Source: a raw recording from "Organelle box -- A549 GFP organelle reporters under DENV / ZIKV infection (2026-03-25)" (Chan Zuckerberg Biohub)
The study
Live A549 human lung adenocarcinoma cells, each well carrying one GFP-tagged organelle marker (NPM1, H2BC21, ACTB, SLC3A2 or G3BP1), were imaged in 3D every 6 h under four conditions: two uninfected replicate wells, Dengue virus and Zika virus.

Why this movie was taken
It is one field of many in a collection made to follow organelles during infection, and was not chosen for what it shows. For this marker there are 9 Zika, 9 Dengue and 16 uninfected fields; fields of one well may overlap and are not independent replicates. Left: GFP-tagged H2BC21, a chromatin marker, as the archive's maximum projection, which may not span the cells' whole depth (gamma 0.7, fixed contrast; the brightest parts can saturate). Right: label-free phase reconstructed from brightfield, one plane. Scale 0.353 µm per pixel. Four frames, at 0, 6, 12 and 18 h after the first; filming began a few hours after virus was added, dose not given. No channel reports which cells are infected. Cells can move, divide or detach unseen between frames. Bleaching, drift and focus are uncorrected.

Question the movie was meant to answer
In a well given Zika virus, do chromatin, nuclear shape, cell number or cell appearance change over 18 h, and if so, how?

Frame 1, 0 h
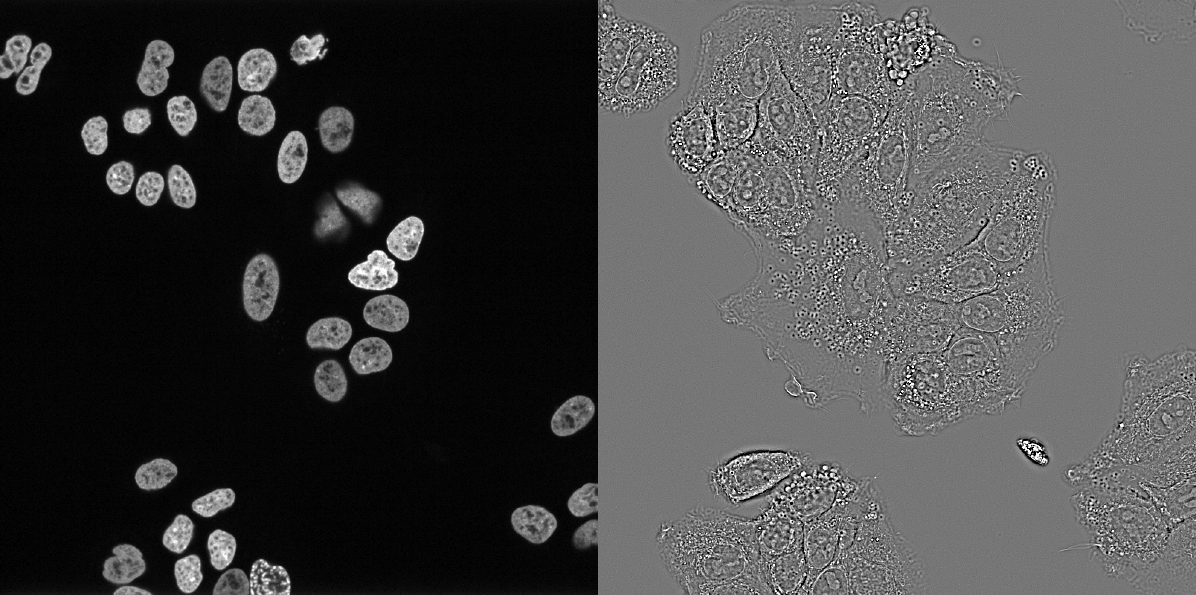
A549 cells, an epithelial line from a human lung adenocarcinoma, grow here as flat, cohesive islands with thin, spread edges and bare substrate between them. Each nucleus packages its DNA around histones, so tagged H2BC21 reports where chromatin lies and how tightly it is packed; the dark holes are mostly nucleoli, which contain little chromatin. Zika virus copies its RNA on ER membranes in the cytoplasm, so any change in chromatin would probably be indirect, through stress signalling, a cell-cycle block or cell death. The experiment asks whether such changes appear over 18 h.

At this point most of the roughly 35 nuclei look like ordinary interphase nuclei, smooth and oval with finely textured chromatin. A few differ. A bright, crumpled nucleus at the top island's upper edge sits in a cell crowded with rounded vesicles or surface blebs; it could be stressed, dying or simply contracted. A bright, lobed nucleus lies within the island, and one at the lower border has its chromatin gathered into coarse, bright clumps in a cell that is still flat, probably prophase. Two blurred neighbouring nuclei probably lie out of the sharply imaged depth. One broad cell with a large nucleus is full of vesicles, perhaps vacuoles or lipid droplets. None of this can be assigned to Zika: infected cells are unmarked, and uninfected wells of this experiment also contain misshapen nuclei and cells packed with vesicles or blebs.

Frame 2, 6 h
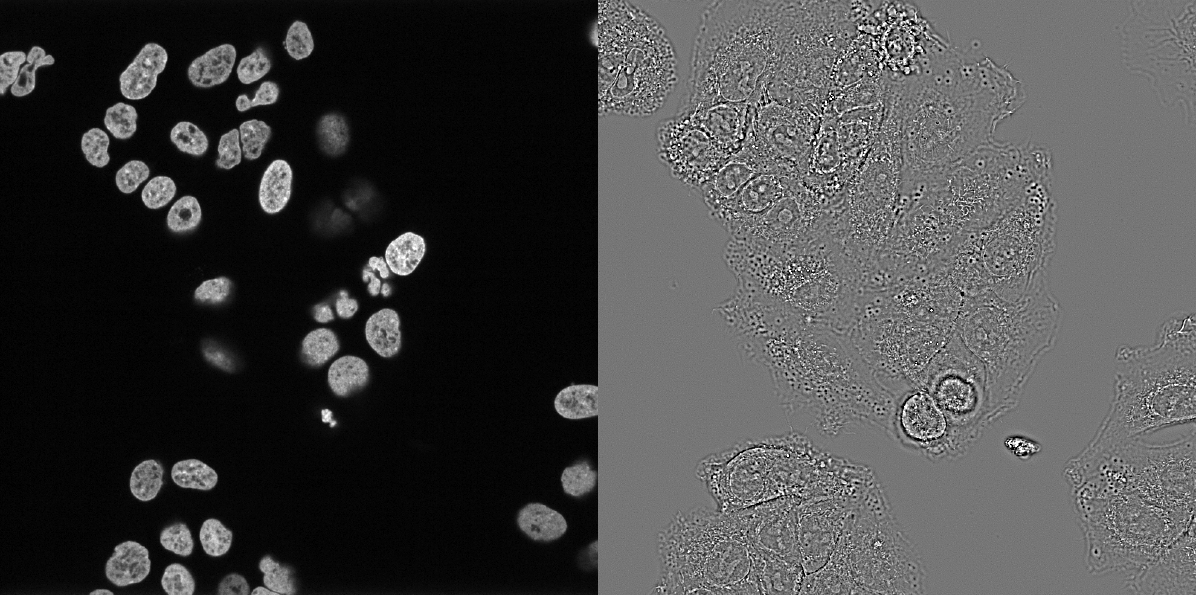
Over these 6 h the cells keep dividing, though some nuclei come out misshapen. The broad vesicle-filled cell probably divided: its one large nucleus, about 250 µm² across its face, has given way to two smaller ones, each in a vesicle-containing area. The bright, lobed nucleus has been replaced by two clusters of small lobes. Their chromatin is still textured and the cells there remain flat, so faulty chromosome segregation, with lobes re-forming separately in two daughters, fits better than apoptosis, though the division went unseen. A dumbbell-shaped nucleus higher in the island could have a similar origin. At the island's lower end, two rounded cells press against each other where a single vesicle-rich cell lay, probably the two daughters of a division that is just finishing. Chromatin shows in only one of them, as tiny, bright clumps, and none in the other, so most of their chromosomes probably lie outside the imaged depth; apoptosis cannot be excluded.

The crumpled nucleus is no longer visible; a smooth oval nucleus now lies in the vesicle-packed cell, so this is probably a living cell whose nucleus has smoothed out, although replacement by a neighbour went unwatched. The coarse nucleus at the lower border has given way to smoother, irregular chromatin, which fits mitosis. The blurred nuclei look dimmer, probably from depth rather than chromatin loss. Misshapen and lobed nuclei are also common in the uninfected wells of this experiment, so none of this can be pinned on Zika.

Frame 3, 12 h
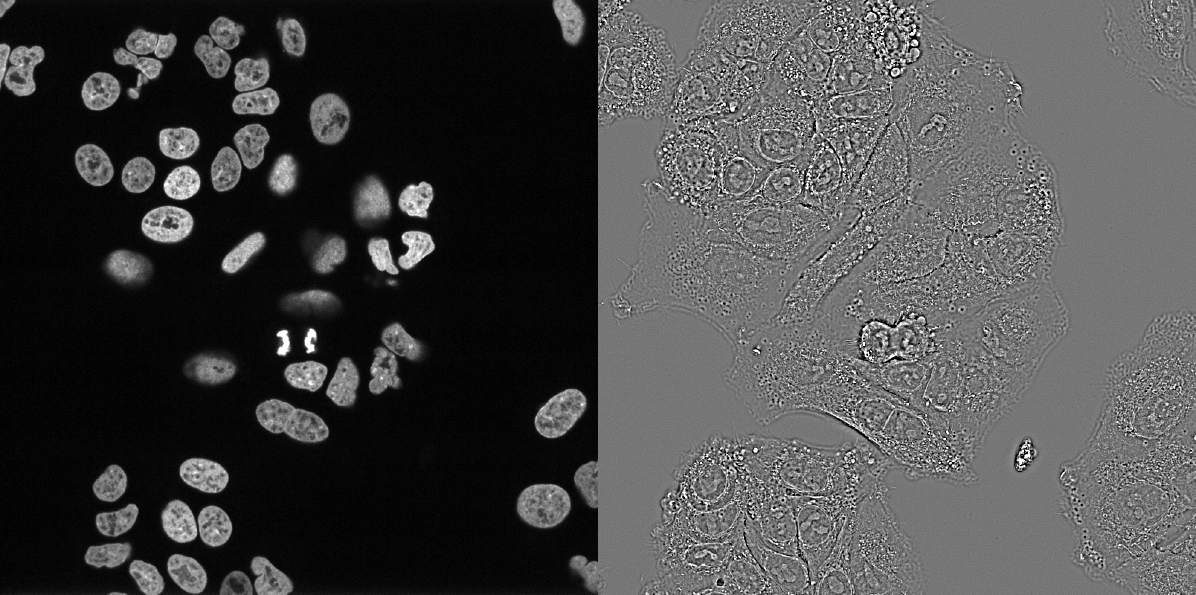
The culture is still growing, so whatever infection is present has not stopped division across this field. Visible nuclei rise from roughly 40 to just over 50, partly perhaps through nuclei entering the field or the imaged depth. One cell is caught in late anaphase or telophase: two compact chromatin plates have separated by about 10 µm, with no chromatin bridge visible, while its rounded body pinches between them. The rounded pair at the island's lower end has given way to flat cells with two apposed, normally textured nuclei, which supports a finished division over apoptosis.

Other divisions probably went wrong. High in the top island, one large, indented nucleus (about 230 µm² at 6 h) has been replaced by a group of some four unequal lobes with a thin trail of small fragments. Their chromatin is textured and the surrounding cytoplasm stays flat, so chromosomes were probably scattered in an unseen mitosis and wrapped in separate envelopes, the fragments as micronuclei; a nucleus breaking up in interphase is the alternative.

The earlier multilobed clusters are gone; notched and lobed nuclei lie nearby, with small, faint chromatin fragments. Lobes may have merged as nuclei re-formed, but lineage is uncertain. Blurred nuclei nearby are brighter now, supporting depth over chromatin loss. Irregular nuclei are no commoner here than in uninfected fields of this experiment, so they cannot be credited to Zika.

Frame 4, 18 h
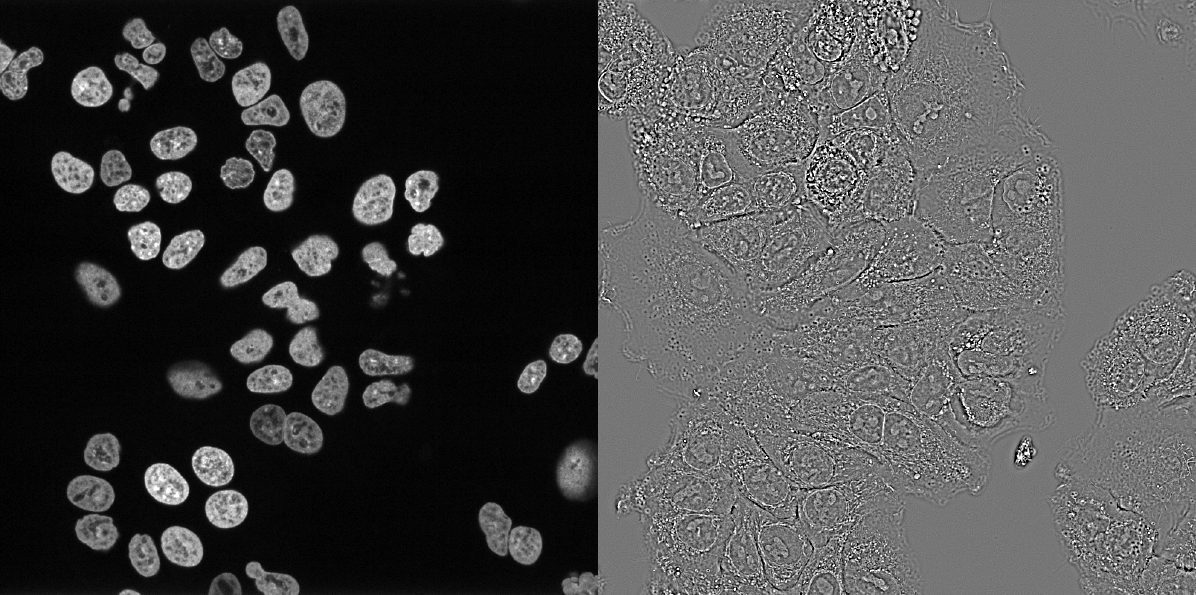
The culture has kept dividing to the end of filming, so this field shows no general block to division or loss of cells. The anaphase plates are gone, and two near-equal nuclei, about 135 µm² each, lie on either side of where they were, in flat cells with loosened, textured chromatin: most likely the daughters of a completed mitosis, although other nuclei lie close by. Pairs of smaller nuclei where single ones lay, in the top island and the right-hand island, suggest other divisions, and visible nuclei reach about 55, against roughly 35 at the start. Two uninfected fields of this experiment rise by a similar factor over the same 18 h. Several nuclei that were blurred now show sharp, ordinary texture, confirming depth rather than chromatin loss.

Abnormality is local. High in the top island the unequal lobes and small fragments seen at 12 h are still there, now rounder, and their cells stay flat; that persistence favours micronuclei after missegregation over apoptosis. Beside a small two-part nucleus, several faint fragments lie where one or two did, and micronuclei again seem likelier, though a breaking nucleus is possible. Farther down the top island, one of two neighbouring nuclei has become small and crinkled in a cell that has contracted and turned granular or vesicle-crowded, perhaps stressed. Zika causes vacuolation in neural progenitors (PMC9555206), but granular cells with crinkled nuclei also occur in an uninfected well, where one spread again and its nucleus smoothed, so this look marks neither infection nor death by itself.

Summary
A549 cells grow as cohesive epithelial sheets. Tagged H2BC21 marks their chromatin: finely textured in interphase, compacted for mitosis, loosened again as daughter nuclei re-form. Zika virus replicates in the cytoplasm, so it would probably reach chromatin only indirectly.

At 0 h, most of the roughly 35 nuclei were ordinary interphase nuclei, with a few bright, lobed or clumped ones. By 6 h, the lobed nucleus had been replaced by clusters of small lobes, and a touching pair of rounded cells, probably finishing division, lay where a single cell had been. By 12 h, flat cells with paired nuclei lay in their place, another cell was caught separating two compact chromatin plates, and a large nucleus in the top island had been replaced by unequal lobes with small fragments. By 18 h, the plates had most likely become two textured nuclei, while the lobes and fragments persisted. Visible nuclei reached about 55, some perhaps by entering the field or the imaged depth. A crinkled nucleus also appeared in a contracted, vesicle-crowded cell.

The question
The movie partly describes what changed, and nothing in it separates this field from uninfected cells. Visible nuclei rose from about 35 to 57 (1.6-fold); two uninfected fields rose from 31 to 50 and from 25 to 44 over the same time. Median nuclear size and chromatin signal at 18 h stayed within a few per cent of their starting values, and the sheets spread to cover more substrate, so there was no field-wide arrest, condensation or cell loss. About 12 to 22% of nuclei here had irregular outlines, within the 11 to 39% seen in three uninfected fields, which also contain lobed nuclei, vesicle- or bleb-packed cells and crinkled nuclei. These are few fields, those of one well are not independent, and infected cells are unmarked, so a small effect could be missed. In other work, ordinary A549 cultures given little Zika virus kept normal confluency for six days, apparently protected by RIG-I signalling (PMC7349056). Normal behaviour could therefore mean few infected cells, tolerated infection or too little time.

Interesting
1. Two places show probable missegregation. Lobe clusters at 6 h gave way to notched and horseshoe-shaped nuclei at 12 h, with fragments nearby at 18 h; in the top island a large nucleus gave way between 6 and 12 h to lobes and fragments that lasted at least 6 h. Zika raises such errors in neural progenitors (PMC5180086), but misshapen nuclei are as common in the uninfected fields compared here. Confidence is moderate for abnormal nuclei, low for lineage and for any viral cause. Imaging every few minutes with a lamin or envelope marker and a marker of infection would test it.

2. A vesicle- or bleb-packed cell persisted at the top island's edge in all four frames. Its nucleus was crumpled only at 0 h; a smooth oval nucleus with ordinary texture lay there from 6 to 18 h, so it is probably alive. Uninfected wells hold similar cells whose misshapen nuclei smooth out, so contraction and re-spreading is the likelier reading, with replacement of a dead cell possible. Viability and membrane dyes with frequent imaging, plus viral envelope staining, would distinguish these.

3. The upper and lower islands, separated at 0 h, nearly touched at 6 h, were joined by 12 h and broadly continuous at 18 h. Spreading and proliferation probably both closed the gap. The closure is clear, their shares are not. Tracking cells with and without a division blocker, in infected and uninfected wells, would separate them.

